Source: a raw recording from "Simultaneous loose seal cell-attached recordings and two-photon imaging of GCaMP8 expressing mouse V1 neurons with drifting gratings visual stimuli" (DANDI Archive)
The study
The authors test how quickly and sensitively green calcium sensors (jGCaMP8s/m/f, jGCaMP7f, XCaMP-Gf) report action potentials in layer 2/3 neurons of mouse primary visual cortex, pairing two-photon imaging with loose-seal recording of one neuron per field.

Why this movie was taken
It is one of many such recordings, not chosen for what it shows. A lightly anaesthetised male mouse expresses jGCaMP8s in neurons (AAV, synapsin promoter); it brightens as calcium rises. Logged depth 100 µm; 0.42 µm pixels. Top: fluorescence. Bottom: same field, dF/F against each pixel's 25th percentile in the clip, black -20.8% to white +118.2%. The pipette-recorded pyramidal neuron is about 28% from the left, 68% from the top of each panel. Clip 0 to 59.52 s, 243 frames, each averaging 30 raw frames (about 0.25 s), so faster changes are blurred. Motion-corrected by the authors; smoothed; bleaching uncorrected. Full-field gratings drift for 2 s every 4 s from 1.7 s: 270, 0, 270, 90, 0, 0, 0, 180, 270, 90, 90, 90, 180, 270, 270°. Pipette spikes (approximate; s, count): 6.3, 10.7 (3), 26.6 (2), 30.6 (4), 38.0 (3), 39.0 (3), 43.1, 46.1, 46.9, 57.8 (3), 58.7.

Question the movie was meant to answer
Does fluorescence in cell bodies and neuropil change, where and when, and how does it relate to the gratings and the recorded neuron's spikes?

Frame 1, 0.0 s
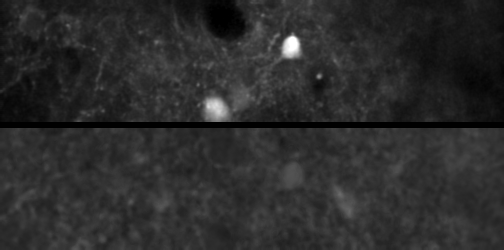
This is the upper cortex of a mouse primary visual area, where pyramidal cells and interneurons sit in a dense felt of dendrites, axons and synapses, the neuropil. An action potential opens voltage-gated calcium channels, and the calcium that enters binds jGCaMP8s, which brightens until pumps and buffers clear it. Neuropil signal pools many thin processes, so it reports population input and local activity more than any one cell. Drifting gratings will test whether these elements respond and prefer particular directions, while the pipette gives the recorded neuron's true spikes.

Now, before the first grating, the tissue is near its resting level: dF/F is low and almost uniform. Two somata are very bright at rest, filled across the nuclear region, which probably reflects heavy sensor expression, possibly with raised calcium; brightness alone does not show firing. Fine beaded processes, likely axons and dendrites, run between them, and the large dark round gap is probably a blood vessel. The recorded neuron barely stands out from the surrounding neuropil, and no spike is logged yet. The upper bright soma and an elongated patch to its lower right sit slightly above their own baselines, perhaps from weak spontaneous activity or slow drift.

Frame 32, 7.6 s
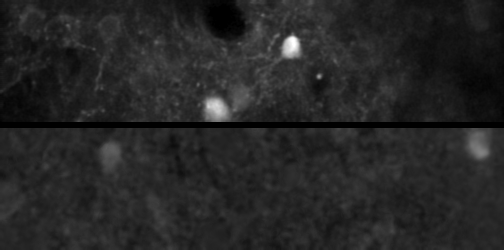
The network fires in brief, shared bursts, and a few neurons add much larger responses. Neuropil calcium rises together with thin processes during the first grating (270°), from about 2.0 s to a peak near 2.7 s, and is back down by 3.9 s. It rises again at 5.2 s, before the second grating, so some of this activity is spontaneous, probably synchronous input under light anaesthesia. During the second (0°), at 6.4 s, two left-hand somata flare as rings: calcium enters their cytoplasm while the nucleus stays dimmer. One then fills completely at 6.6 s, the largest response so far, as a far-right soma lights and stays bright to about 7.4 s. By 7.6 s the neuropil is quiet and the filled soma is a fading disc, probably because nuclear calcium clears more slowly. One trial cannot show direction tuning.

The recorded neuron's single spike at 6.3 s gives no soma signal distinct from the neuropil. The two resting-bright somata rise only about 5-10% in each burst, far less than the neuropil. A high resting signal, from strong expression or poor health, would leave them little range. The elongated patch faded by 1.2 s, favouring brief activity over drift.

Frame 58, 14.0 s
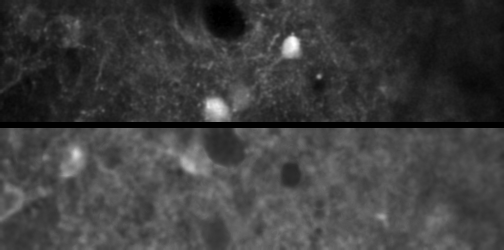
The recorded neuron now shows that its soma can report spikes. During the third grating (270°), at 10.8 s, just after its three logged spikes, calcium fills its cytoplasm as a bright ring around a dimmer nucleus, about 45% above the surrounding neuropil. By 11.8 s the ring is gone, probably through extrusion and buffering. Its single spike at 6.3 s gave no clear signal, which fits a larger calcium load from a short burst, though 0.25 s averaging may hide small transients.

The neuropil follows its own rhythm. It dips below baseline at 8.6 s, then rises from 9.1 s, before the third grating (9.7 s), as an upper-left ring flares. The grating adds nothing further to this spontaneous burst, although a soma beside the vessel flares with its processes at 10.1 s. The neuropil rises twice more between gratings, at 12.3 and 13.0 s, and is almost back to baseline by 13.5 s. It then climbs promptly after the fourth grating (90°) begins at 13.7 s, which fits visual drive. Somata at the left and beside the vessel brighten by 14.0 s, and a far-left ring with its process, lit at 13.0 s, is lit again. The recorded neuron, with no logged spike, stays dimmer than its surroundings, so local population activity does not ensure that it fires.

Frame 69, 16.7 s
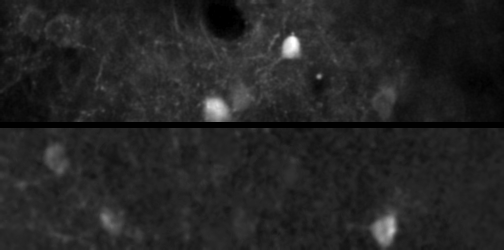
The fourth grating (90°) is accompanied by a sustained active state that collapses at its end. Neuropil calcium, near baseline just before onset, climbs to about 30% by 15.0 s, holds there to about 15.5 s, falls as the grating ends at about 15.7 s and is low across the field by 16.2 s. This rise and fall fit visual drive, although the spontaneous rise at 13.0 s shows that the circuit was already excitable, and one trial cannot exclude coincidence.

Single processes stand out within it. The far-left process stays lit to 15.2 s, and two thin processes beside the vessel brighten along much of their visible lengths at 15.0-15.2 s. They are probably dendrites carrying back-propagating or local dendritic spikes, though axons are possible.

By 16.7 s, about 1 s after grating offset, three somata are bright while the neuropil is quiet. The strongest, at lower right, was faintly rising at 16.2 s. They may be offset responses or spontaneous firing. One lies near the recorded neuron, which itself remains silent, matching its spike log. The two resting-bright somata change far less than the neuropil and lag behind it.

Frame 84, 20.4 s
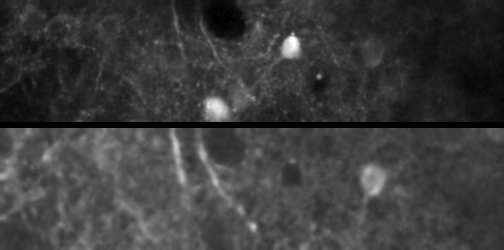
The fifth grating (0°) is followed by a modest but prompt population response. The neuropil is quiet at 17.2 s, is raised across the field by 18.0 s, about 0.3 s after onset, and stays raised to 19.2 s. That fits visually driven input, though one trial cannot exclude a coincident burst. It is already quiet by 19.4-19.7 s, as the grating ends, so firing probably waned slightly before offset.

Individual somata take brief turns. The lower-right soma fades to 17.2 s, then flares again at 17.5 s, before the grating and more strongly than before, and is lost by about 18.9 s, so its firing is not simply an offset response. One beside the upper edge lights at 18.5-18.7 s, then a far-left ring at 19.2 s.

A second wave starts at about 19.9 s, 0.2 s after offset, and is stronger by 20.4 s, so it is either an offset response or spontaneous. A right-hand soma with an attached process lights at its start, and the same two processes beside the vessel relight, probably dendrites sharing input or a parent cell. The recorded neuron, logging no spikes, gives no ring at 20.4 s, although a thin oblique process crosses it then.

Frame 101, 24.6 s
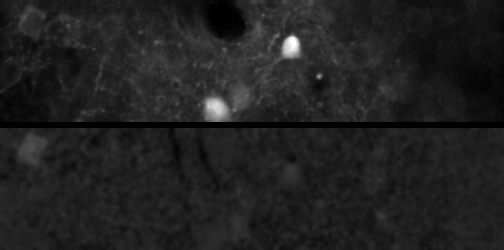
The network keeps cycling between active and quiet states, and this cycle probably shapes its answer to the sixth grating (0°, on at 21.7 s). The wave seen at 20.4 s dips at 20.7 s, returns larger to peak at about 21.4 s, and has collapsed by 21.9 s. Apart from a slight rise at 22.1 s, the neuropil stays quiet to 22.6 s, about 0.9 s into the grating, then is active at 23.1-23.9 s and quiet again by 24.6 s. The fifth grating, with the same direction, was followed by activity within 0.3 s, so its visual timing now looks less secure. Probably the circuit was still recovering from the preceding wave, or the later wave was spontaneous.

Cells join separately: a soma beside the vessel flares at 22.1 s while most of the neuropil is quiet and is fading by 22.6 s, a far-left ring follows at 23.1 s, and an upper-left soma flares with its processes at 23.9 s. Its bright cytoplasmic ring becomes a faint filled disc by 24.6 s, again suggesting slower nuclear clearance. The recorded neuron shows no distinct response, matching its silence. The two vessel-side processes end below baseline, possibly through a focus shift.

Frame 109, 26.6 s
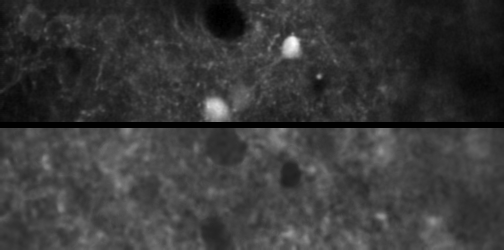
The seventh grating (0°, on at 25.7 s) meets a rested circuit, and the neuropil answers early but builds slowly. Its calcium sinks further from 24.6 s, probably because synaptic drive withdraws in a down-like state. It is still low at 25.8 s, starts to climb at about 26.1 s, has only regained baseline at 26.3 s and is strong across the field by 26.6 s, nearly 0.9 s after onset. A rise from quiet again fits visual drive, but a rested circuit does not guarantee a fast one, which weakens recovery as the sole reason for the late sixth response. Coincidence remains possible.

The vessel and two resting-bright somata change little, looking light against the trough and dark against the wave, so the swing is neuronal rather than a global brightness change.

An upper-left somatic ring and a lower-right process with a bright spot already stand out at 26.3 s. The neighbouring upper-left soma's filled disc fades over about 1 s. The recorded neuron shows no distinct ring at 26.6 s; its two spikes are logged at about this moment, so their calcium may not yet have built up.

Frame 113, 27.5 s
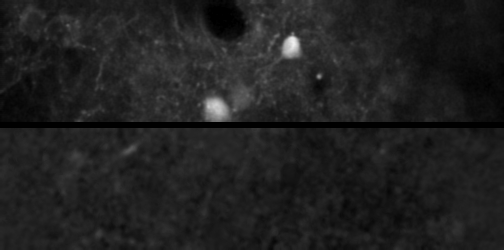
The recorded neuron's two spikes at 26.6 s now reach its soma: by 26.8 s calcium lights a cytoplasmic ring around a dimmer nucleus, even against the active neuropil. By 27.1 s only a faint filled disc remains, and it is lost by 27.5 s. So two spikes, like the earlier three, are visible where one was not, and it fired within the population wave, probably recruited by shared excitatory input.

That wave peaks at about 26.8 s, collapses by 27.1 s and is quiet at 27.5 s, with the grating (0°) still on. A visual drive may have triggered a brief network burst that then ended itself, probably through inhibition or synaptic fatigue.

Single elements stay active after the collapse. An upper-left soma and its adjoining process flare at 27.3 s and nearly vanish by 27.5 s, a soma near the vessel brightens faintly, and a nearby oblique process, lit during the wave, brightens again at 27.5 s. The lower-right soma and its process fade with the wave.

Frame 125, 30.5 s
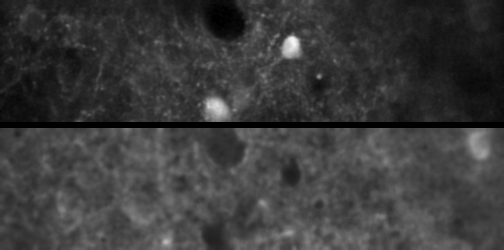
The circuit rests, then is recruited again. Neuropil calcium sinks to a deep trough at 28.5 s, recovers slightly at 29.0 s and dips again by 29.5 s. The eighth grating (180°) starts at 29.7 s; calcium is raised across the field at 30.0 s and much stronger at 30.5 s. This rise within 0.3 s of onset, again from a quiet state, strengthens the case for visual drive.

At 29.5 s, before the grating, two points flare while the neuropil is quiet: one above the upper resting-bright soma, faint by 30.0 s, and one to the right of the recorded neuron, still lit at 30.5 s. They are probably dendrites in cross-section, spines or boutons.

A thin oblique process crossing the recorded neuron lights at 30.0-30.3 s, before that cell's logged spikes. It may be a neighbour's dendrite, or the neuron's own receiving synaptic input. At 30.5 s a far-right soma shows a bright cytoplasmic crescent. The recorded neuron shows no clear ring above the neuropil yet; its four spikes are logged at about this moment. Both resting-bright somata sit below baseline, as the neuropil did in the trough, and a slight focus shift could add to this.

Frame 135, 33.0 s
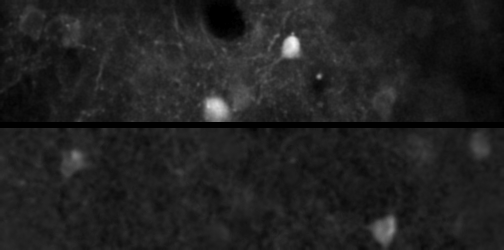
The recorded neuron's four spikes at 30.6 s reach its soma. At 30.7 s calcium lights a strong cytoplasmic ring around a dimmer nucleus, about 70% above the surrounding neuropil and larger than after two or three spikes. By 31.0 s it is a filled disc at about half that excess, faint by 31.2 s and gone by 31.7 s. So the ring-then-disc sequence repeats, as calcium enters near the membrane, spreads and then clears. The oblique process beside it is not prominent at the peak, so it does not simply follow this cell's spikes. Again the neuron fired inside the neuropil wave, which peaks at 30.7-31.0 s and is largely over by 31.5 s, just before the grating (180°) ends.

Cells differ in how long they hold calcium. A soma beside the vessel flares with its process at 31.0 s and is a faint disc by 31.7 s. The far-right soma stays bright from 30.7 to 31.7 s, then decays after offset, which suggests sustained firing during the grating.

After offset, single somata take turns while the neuropil stays low. An upper-left soma with its processes and a right-hand ring peak at 32.5 s; a lower-right soma follows by 33.0 s. The last also lit about 1 s after the fourth grating, but its stronger flare just before the fifth argues against a pure offset response.

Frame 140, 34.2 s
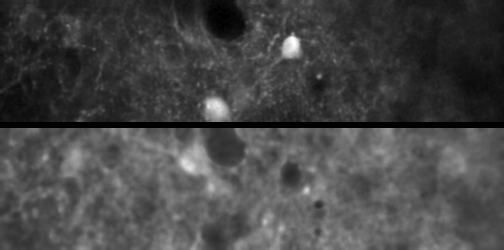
The ninth grating (270°, on at 33.7 s) again recruits the network from a quiet state. Neuropil calcium is lowest at 33.2 s and only slightly higher by 33.7 s, then clearly raised at 33.9 s and strong across the field at 34.2 s. This fourth rise within about half a second of onset supports visual drive, although the small earlier increase hints that the circuit was already recovering.

Two somata act before the grating. The upper-left and lower-right cells fade at 33.2 s and both brighten again at 33.4 s, probably from a second spontaneous bout. The upper-left cell peaks at 33.7 s and sinks into the rising neuropil by 34.2 s, while the lower-right cell fades. The soma beside the vessel instead joins the wave, lighting with its processes at 33.9 s.

The recorded neuron stays dimmer than its surroundings, matching its silence, although it fired during the third grating of this direction. The upper resting-bright soma dips below baseline from 33.4 s, perhaps through a slight focus shift.

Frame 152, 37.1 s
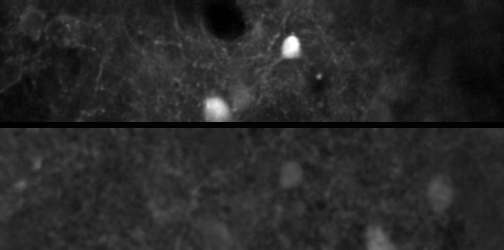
The network stays active through the ninth grating (270°) instead of shutting itself off partway, as it did in the seventh. Neuropil calcium remains high to 35.4 s, eases at 35.7 s as the grating ends, then recovers from 35.9 s and holds to 36.6 s before collapsing by 37.1 s. This second phase begins within about 0.2 s of offset, so it is an offset response, a spontaneous burst or simply the same state continuing. The upper resting-bright soma dims at 34.2 and 35.2 s but less so at 34.7 s, so small focus shifts may add to the flicker during the grating.

Different cells join each phase. The soma beside the vessel is lost by 34.7 s, when an upper-left soma flares briefly. The second phase relights the two vessel-side processes together, again suggesting shared input or a parent cell, plus far-left processes and a tapering element beside the recorded neuron. A soma cut by the lower edge fires too; it lies just next to the lower-right cell that lit after earlier gratings, so this is not the same cell repeating an offset response. It and a right-hand soma outlast the collapse.

The recorded neuron, with no logged spikes, shows no ring.

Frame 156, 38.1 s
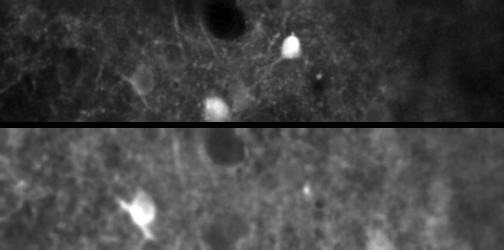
The recorded neuron gives a calcium signal as strong as the one after its four spikes, within a population wave that follows the tenth grating (90°, on at 37.7 s). The neuropil is quiet to 37.6 s, slightly raised at 37.9 s and strong across the field by 38.1 s. This rise within half a second of onset, again from a quiet state, adds to the case for visual drive.

The neuron's three spikes are logged near 38.0 s. By 38.1 s calcium fills its soma, and a process lights on either side of it. These may be proximal dendrites invaded by back-propagating spikes. However, together they follow the oblique course that lit at 30.0-30.3 s before any spike and was not prominent at the four-spike peak, so they may instead be one neighbouring dendrite passing over the soma. Part of this course is faintly lit at 37.9 s, when the soma is not. Three spikes gave a weaker ring at 10.8 s, so spike timing, focus or this overlapping process probably also affects the signal.

One vessel-side process relights clearly, the other more weakly, and a small spot near the upper resting-bright soma flares. The lower-edge soma persists from the previous bout.

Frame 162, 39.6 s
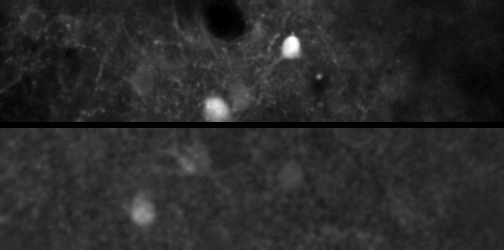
The recorded neuron fires in two bouts during the tenth grating (90°), each within a neuropil wave. Its first calcium load has lost about a third of its brightness by 38.4 s and falls to about 40% of its peak by 38.6 s, as the field quiets. The neuropil then rises again, more modestly, at 38.9-39.1 s, and three more spikes are logged near 39.0 s. Renewed network input probably recruited it again, but its silence during the fourth grating, also 90°, argues against reliable direction driving.

The oblique process brightens first, at 38.9 s, while the soma's own signal has not yet risen; the soma fills by 39.1 s. If it is the neuron's dendrite, synaptic input may have loaded it before the spikes; if it is a neighbour's, it merely shares the renewed input. The vessel-side processes vanish in that same frame, so a focus shift may exaggerate this lead. By 39.4 s the process has largely faded while the soma remains a filled disc, nucleus included, which dims by 39.6 s.

The vessel-side processes return weakly by 39.1-39.4 s. At 39.6-39.8 s, as the neuropil falls quiet near grating offset, a soma beside the vessel lights with its processes.

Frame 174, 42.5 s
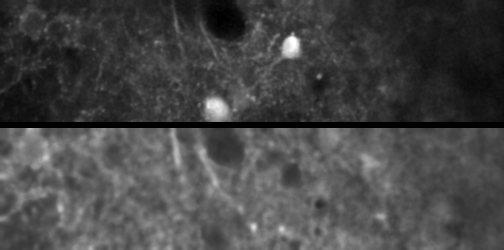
The circuit rests and is then recruited again by the eleventh grating (90°, on at 41.7 s). Neuropil calcium falls to its deepest trough, nearly 20% below baseline, at 41.6 s, is modestly raised at 42.1 s and strong across the field at 42.5 s. This prompt rise from a quiet state further supports visual drive.

The recorded neuron's soma fades by 40.1 s, but a faint filled disc lingers to 41.6 s, longer than before. Slow nuclear clearance after two bouts probably contributes, though low neuropil also makes it easier to see. Another soma, toward the lower right, fires briefly at 39.8-40.1 s.

Cells and processes lead the wave at 42.1 s: a soma at the upper edge, a triangular soma and both vessel-side processes, one running toward that triangular soma and possibly its dendrite. The oblique process that lit with the recorded neuron at 38.1-39.1 s also lights along the same line, yet the neuron logs no spike and its soma does not fill. The process is lost by 42.5 s. So this process can act without the cell's spikes: it is probably a neighbour's dendrite crossing the soma, although local synaptic calcium in the neuron's own dendrite is possible.

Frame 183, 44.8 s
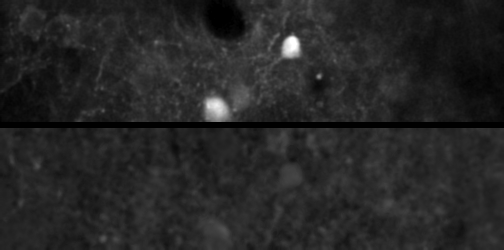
The recorded neuron now gives its first likely signal after a single logged spike. At 43.0 s, about when the 43.1 s spike occurs, the oblique process lights across its soma; at 43.3 s the soma itself is a filled patch about 25% above the active neuropil, fading by 43.5 s and lost by 43.8 s. This qualifies my earlier contrast: one spike may be visible, though that process, residual calcium or overlying neuropil may have supplied part of it. It again fired within a population wave.

That wave outlasts the eleventh grating (90°). Neuropil calcium peaks at about 41% at 42.8-43.0 s, stays near 30% past offset (about 43.7 s) to 44.0 s, falls at 44.3 s and is back at baseline by 44.8 s. The plateau suggests firing continued after the stimulus, since calcium decay alone should have dimmed it.

Cells take different shares. The vessel-side processes fade by 43.3 s, a soma above the lower resting-bright cell lights at 42.8-43.3 s, and the far-left process and a right-hand soma persist to about 44.0 s. The two resting-bright somata rise too, by about 20%, slowly and still less than the neuropil.

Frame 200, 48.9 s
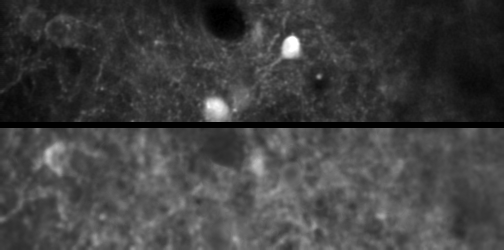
The recorded neuron fires twice, once early and once late in the twelfth grating (90°, on at 45.7 s), and both single spikes are visible. At 46.2 s, about 0.1 s after the first, its soma brightens about 23% above the active neuropil, and a branched process leading away from it lights too, possibly a dendrite invaded by the spike, although synaptic calcium could contribute. Both have largely faded by 46.7 s. At 47.0 s, just after the 46.9 s spike, the soma lights again by about 20% and lingers as a faint disc at 47.2 s, when the neuropil is quiet. That second signal, without a bright process or a wave, is the clearest evidence yet that one spike can suffice.

The network again responds promptly from quiet: neuropil calcium is up by 46.2 s, then declines to baseline by 47.2 s with the grating still on. A small rise at 47.5-48.0 s spans grating offset, and a right-hand soma lights at its end. An upper-left soma flares as a crescent at 48.2 s as the neuropil quiets, and by 48.9 s a field-wide wave follows, recruiting the far-left process and a soma beside the vessel. Starting about 1 s after offset, it is probably spontaneous; the recorded neuron stays silent.

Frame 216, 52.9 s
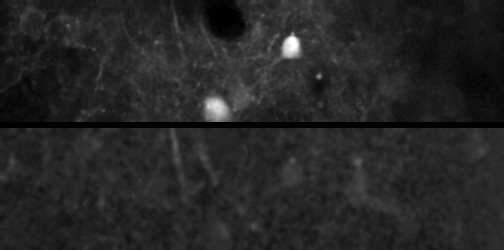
The post-offset wave peaks, and the thirteenth grating (180°, on at 49.7 s) then recruits the network again. At 49.2 s, with the neuropil at its peak, the upper-left soma fires far more strongly than in its earlier crescent and fills, fading as a disc to about 50.2 s. The wave has largely collapsed by 49.7 s. Calcium is slightly raised at 50.2 s, strong by 50.4-50.7 s, still high at 51.6 s, then falls after offset and is low by 52.6 s. The rise took about 0.65 s to reach half its height, much as in the rested seventh trial, so the recent wave did not clearly delay it.

At 50.7-50.9 s a soma beside the vessel lights, overlapping one vessel-side process; it has often fired without those processes, so this does not establish a link. A far-right soma stays bright to 51.6 s and fades after offset, much like the one in the other 180° trial. Direction preference is possible, but two trials cannot establish it.

A right-hand cell with a bright spot and processes lights at 49.4 s and again at 51.9 s, each time fading over about 1 s, probably real activity. The vessel-side processes at 52.4-52.9 s appear amid quiet neuropil. The recorded neuron stays silent without a ring.

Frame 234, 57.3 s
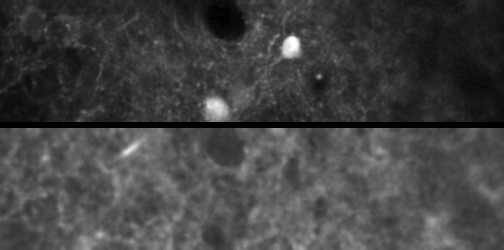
The network answers the fourteenth grating (270°, on at 53.7 s) and then fires a stronger wave before the next one. Neuropil calcium is quiet at 53.6 s and raised across the field by 54.4 s, which fits visual drive from a rested state. It has largely collapsed by 54.9-55.1 s with the grating still on, so the response again ends before the stimulus does. Calcium then stays near or slightly below baseline, apart from a small rise at 56.1 s, when a soma beside the vessel flares with its processes and fades within about 0.5 s. The neuropil surges from 57.1 s, 0.6 s before the fifteenth grating. This wave is probably spontaneous, and such waves could be mistaken for prompt visual responses.

A short oblique process at the upper left flares within it, probably a dendrite. The upper resting-bright soma loses its small tip, so a focus shift may have helped reveal that process, but hardly explains the field-wide surge.

The vessel-side processes are lit at 52.9-53.6 s amid quiet neuropil, and a lower-right soma brightens faintly at 53.6 s, before the grating. The recorded neuron, silent until 57.8 s, shows no ring.

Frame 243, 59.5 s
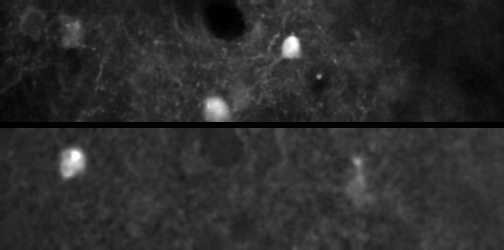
The last trial (270°, on at 57.7 s) adds to a wave already under way, so it cannot show a clean visual onset. Neuropil calcium, high since 57.3 s, peaks at 58.0-58.3 s, has fallen by 58.5 s, pauses near 20% at 58.8-59.0 s and is close to baseline by 59.5 s with the grating still on, another burst that ends before its stimulus.

The recorded neuron fires within it: a cytoplasmic ring stands out at 58.0 s after its three spikes near 57.8 s and is essentially gone by 58.5 s. A fainter ring at 58.8 s, about 20% above the neuropil, fits the single spike at 58.7 s and is almost lost by 59.5 s. It is the fourth single spike with a visible signal, this time over falling neuropil.

Two cells flare as the wave falls. An upper-left soma fills at 58.5 s and brightens again at 59.3 s, probably through continued firing plus slow nuclear clearance. The right-hand cell with a bright spot lights together with a long process, probably a dendrite, which again points to real activity rather than a focus shift.

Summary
Layer 2/3 neurons share synaptic drive, so calcium rises in field-wide neuropil waves lasting from several hundred milliseconds to about 3 s, separated by troughs (deepest at 25.6, 28.5 and 41.6 s). Single somata and processes add larger, private signals. Many waves begin soon after grating onset (13.8, 18.0, 30.0, 33.9, 37.9, 42.1, 46.2, 54.4 s). Others begin before a grating or after its offset (5.2, 9.1, 13.0, 19.9, 48.7, 57.1 s) and are probably spontaneous or, for some, offset responses. Several waves collapse with the grating still on, perhaps through inhibition or synaptic fatigue.

Cytoplasmic calcium often appears first as a somatic ring, then fades as a filled disc. The recorded neuron shows this after two spikes (26.8-27.1 s) and after four (30.7-31.0 s). An oblique process crossing it lights with its spikes at 38.1 s, but also without them (20.4, 30.0, 42.1 s), so it may belong to a neighbour. Single somata often fire when the neuropil is quiet. The two resting-bright somata rise only weakly and slowly with the waves.

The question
Largely answered. Fluorescence clearly changes in neuropil, somata and processes: compare the trough at 41.6 s with the waves at 34.2 and 42.5 s. Averaged over trials, neuropil calcium rises from about 2% at grating onset to about 20% a second later, more than shifting the onset times at random produces, so visual drive is well supported. Light anaesthesia favours such strong, coherent neuropil responses to gratings in mouse V1 [PMC5519560]. Single trials remain ambiguous: spontaneous waves mimic responses, the third grating added nothing to a burst already under way, and few repeats prevent a tuning claim.

The link to the recorded neuron's spikes is clearer. All bursts of two to four spikes gave a visible soma signal (10.8, 26.8, 30.7, 38.1, 39.1, 58.0 s), about 25-70% above neuropil. Single spikes gave about 20-25% at 43.3 (partly an overlapping process), 46.2, 47.0 and 58.8 s, but nothing distinct after 6.3 s. Signal size did not follow spike count strictly.

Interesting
1. Network history may gate visual responses. The sixth grating arrived as a wave collapsed and its response was late (about 1.2 s), and the third, arriving during a burst, added nothing. However, the thirteenth, also after a wave, was no slower than the rested seventh, and across trials delay did not track preceding activity. Refractory periods after spontaneous slow waves are known in mouse sensory cortex [PMC9722264]. Confidence: low. Test: trigger gratings at fixed delays after detected waves, and compare with blank trials and the awake state.

2. The recorded neuron's logged spikes all fall while a grating is on, across all four directions, yet it stays silent in waves between gratings (13.0, 20.4, 36.2, 48.9 s). Visual and spontaneous waves may deliver different excitation or inhibition to it. Confidence: low to moderate, from one cell and eight spiking trials. Test: record longer with blanks, then measure synaptic currents by whole-cell recording.

3. The two resting-bright somata look dark against waves (34.2, 42.5 s) but are not inert: they brighten by roughly 5-25% with most waves, lagging and smoothing the neuropil over about 1 s or more. Both are filled across the nuclear region, and nuclear filling with strong GCaMP expression has been linked to aberrant calcium dynamics [PMC9699699]. Confidence: high that they vary with the waves, moderate that this is their own calcium rather than focus shift or nearby signal, low on cause. Test: loose-seal recording, calcium-independent lifetime or co-expressed red reference imaging, and nuclear staining.

